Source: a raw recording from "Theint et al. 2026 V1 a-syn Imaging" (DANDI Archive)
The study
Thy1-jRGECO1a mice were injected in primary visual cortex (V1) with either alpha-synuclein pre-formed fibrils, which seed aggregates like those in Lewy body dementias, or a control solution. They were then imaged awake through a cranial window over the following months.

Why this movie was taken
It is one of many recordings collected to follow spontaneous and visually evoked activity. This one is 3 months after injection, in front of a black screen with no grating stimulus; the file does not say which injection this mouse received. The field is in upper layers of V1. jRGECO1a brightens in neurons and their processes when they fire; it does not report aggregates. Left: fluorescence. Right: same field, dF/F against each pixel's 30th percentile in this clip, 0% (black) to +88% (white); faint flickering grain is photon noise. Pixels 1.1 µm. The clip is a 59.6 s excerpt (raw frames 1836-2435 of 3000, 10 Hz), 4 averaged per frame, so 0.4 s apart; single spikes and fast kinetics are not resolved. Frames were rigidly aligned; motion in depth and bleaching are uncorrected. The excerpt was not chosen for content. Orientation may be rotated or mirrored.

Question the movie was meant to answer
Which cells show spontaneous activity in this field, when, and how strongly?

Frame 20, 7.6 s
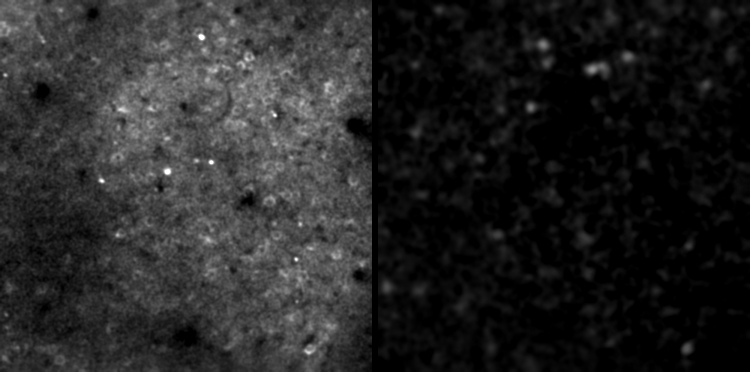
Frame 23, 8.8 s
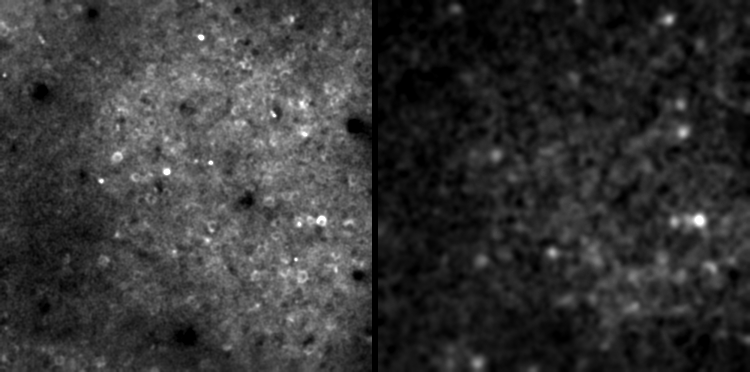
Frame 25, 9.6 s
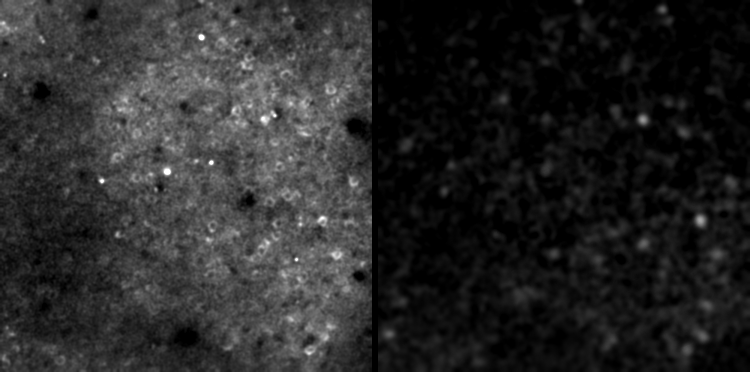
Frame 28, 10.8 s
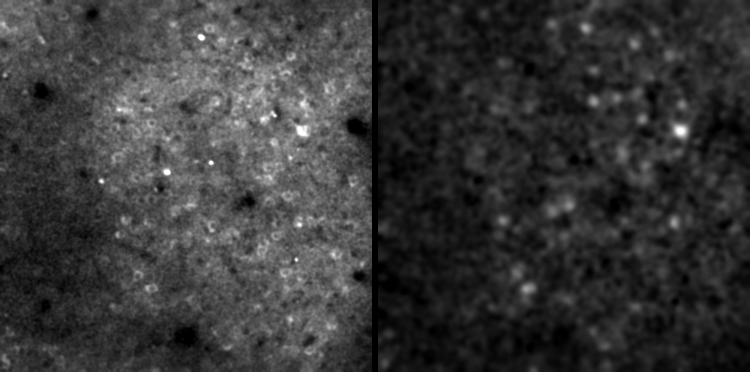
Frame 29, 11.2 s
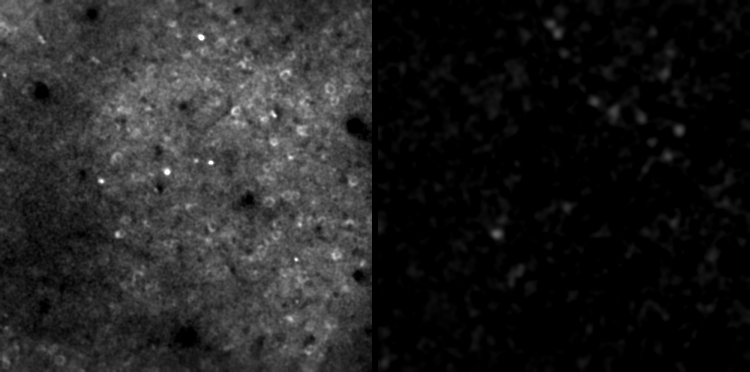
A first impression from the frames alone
A supposed sustained firer is bright at some times and a dark hole in dF/F at others, so it may be a focus gauge rather than a spiking cell. Seen: this site is compact, bright in fluorescence and modestly positive in dF/F at 1.6 to 3.2, 13.6 to 18.4 and 41.6 s. At 25.2, 57.6 and 58.0 s the same place is a round hole darker than the surrounding raised haze. Inference: a calcium-insensitive or weakly responsive bright structure entering and leaving focus would do this, which weakens the sustained-firing reading in notes 7 and 8. It could also mark when a given plane returns. It is in focus around 3.2 and 16.4 s and at 41.6 s, at or near the trio events, but also at 13.6 and 15.2 s, when the trio is not up together, so plane alone may not explain the trio.

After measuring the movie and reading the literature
A 'focus gauge' that is more likely a neuron
A bright spot that sometimes looks like a dark hole is more likely a nerve cell active for seconds at a time than an object drifting through focus, but its bright periods do coincide with small image changes that may be brain movement, so focus cannot be ruled out as a contributor.

The first reader saw one compact body in mouse visual cortex that is bright at some times and a dark hole in dF/F at others, and suggested an object moving through focus. The appearance is confirmed in three of three named hole frames, the last weakly.

The hole is not a dark place in the tissue. In all three frames the body is still brighter than its surround. It is below its own 30th-percentile baseline, which its activity has raised, and the display clips negative values. With a 5th-percentile baseline it is slightly positive, though still less raised than its surround. The hole therefore needs this processing plus a quiet cell in active surroundings. Rigid alignment and averaging over 0.4 s do not create the brightness changes, but the 60 s excerpt holds only three bright episodes.

The focus idea has more support than I first gave it. A plane index from static pixels, chosen because it tracks the site and not calibrated in depth, correlates at 0.66. The site is never bright in 50 low-index frames, is bright in 19 of 29 high-index frames, and all five measured transitions agree in direction. Structure really differs slightly between states. I also withdraw a claimed resting ring: the centre is brighter than the rim.

Three results still favour an active neuron. In one of three episodes brightness stays at 375-389 while the index varies, and frames at the same index outside episodes average 161; the other two episodes offer no matched frames. None of 124 neighbouring bright structures dims as far as the site. Cells with clear transients, trio cell 1 and cell 6, depend on the index as much as the site does (0.40 and 0.42 against 0.41), so the dependence does not single out an unresponsive body.

My preferred reading, at about 70%, is a neuron with prolonged calcium elevation during behaviour that also moves the brain. That cause is inferred: no behaviour, depth stack or full-rate trace was available. An unresponsive body on a steep focal edge remains possible, at about 20%. The trio's pair correlations survive removal of the index, although all five trio frames fall when the site is bright.

Other same-mouse movies show different fields, so the cell was not re-found. The source paper could not be read. The nearest known work, PMC7815594, already explains negative deviations by tonic activity, and PMC7318612 the movement concern. What is left is one ordinary cell.

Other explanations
1. Calcium-insensitive or weakly responsive body entering and leaving focus (about 20%). For: the covariation above; noise-corrected structure differs between states (0.991 vs shifted null 0.9955-0.9987); no resolved ring at rest (centre 110 vs rim 81 above background). Against: constancy across index in episode 2; no structure dims as much; four constantly bright bodies keep dim/bright 0.86-1.03. A body on a steep axial edge could be unusually sensitive, which I cannot exclude.
2. Active neuron with a real minor focus contribution (about 50%, a subset of the preferred reading). For: inert body A falls to 0.86 and debris to 0.77 in the dim state.
3. Index reflects local activity or neuropil, not motion (possible; unresolved). For: spiking cells load on it (trio 1 r 0.57). Against: debris and inert A also load (0.46, 0.51; debris may lie inside the mask).
4. Active inhibition below rest in the hole frames (about 5%): dim frames approach one floor and a low baseline removes negativity.
5. Unhealthy nuclear-filled neuron (about 10%): filled when bright, but centre/rim 1.48 is ordinary for 202 other active cells (median 1.51), and contrast falls 386 to 207 in one step.
6. Lateral misregistration: rejected as main cause (about 0.2 px SD; 1 px lowers contrast only 405 to 395).

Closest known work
Nearest: PMC7815594 (opened): tonic activity gives a high fluorescence baseline, and pauses appear as negative deviations. Same principle as the hole; differs in organism, indicator and use of simulations. Nothing general is left as new, only this one cell.
PMC7318612 (opened): running shifts the V1 imaging plane, commonly up to 5 µm and never above 8; somata about 10 µm wide change little over a few µm; a cytoplasmic label is a weak depth gauge (similarity 0.81-0.96 at ±5 µm). Same concern; it had a reference stack, absent here.
PMC4846379 (opened): jRGECO1a non-responsive lysosomal puncta, NES, no nuclear filling.
PMC6181368 (opened): Thy1-jRGECO1a mice, lysosomal accumulation, no nuclear filling.
PMC8643497 (opened): hyperactivity after fibril seeding; not tested here, treatment unknown.

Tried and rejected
My earlier ring argument is withdrawn: the dim state looked like a ring, but its centre is brighter than its rim (110 vs 81).
My earlier statement that hole frames mark no special object was too wide: 3 or more is uncommon.
Static slope and frame-to-median correlation: weak relation to the site (r -0.13, p 0.27; r -0.25, p 0.04); hole frames 0.88-0.90, typical 0.89. PMC7318612 shows such similarity measures are insensitive to depth.
In-plane blur control: mimicking the dimming would cut static slope to about 0.3; observed 0.99 and 1.01. Blur is not axial displacement.
Shift, gain and blur regressors: at most r 0.19 near the site, but a farther ring gave blur r 0.39.
Ten static components explain R2 0.44-0.53 of the site (null p95 0.30-0.38) and 0.53 of trio 1.
Disattenuated index could account for up to 50% of site variance. With other masks r is 0.45 and 0.59. No clear calcium-like lag: r peaks at zero and is nearly symmetric.
Held-out prediction was also good for debris (0.62), trio 1 (0.65), cell 6 (0.59) and inert A (0.39), and poor for cell 5 (-0.10).
Trio: 5 of 5 all-on frames (3 events) lie in the site's brightest third (p 0.047), supporting the reader's link. Pair correlations after removing the index: 0.53 to 0.44, 0.46 to 0.40, 0.78 to 0.76; 27 frames in the same index range lack the trio.

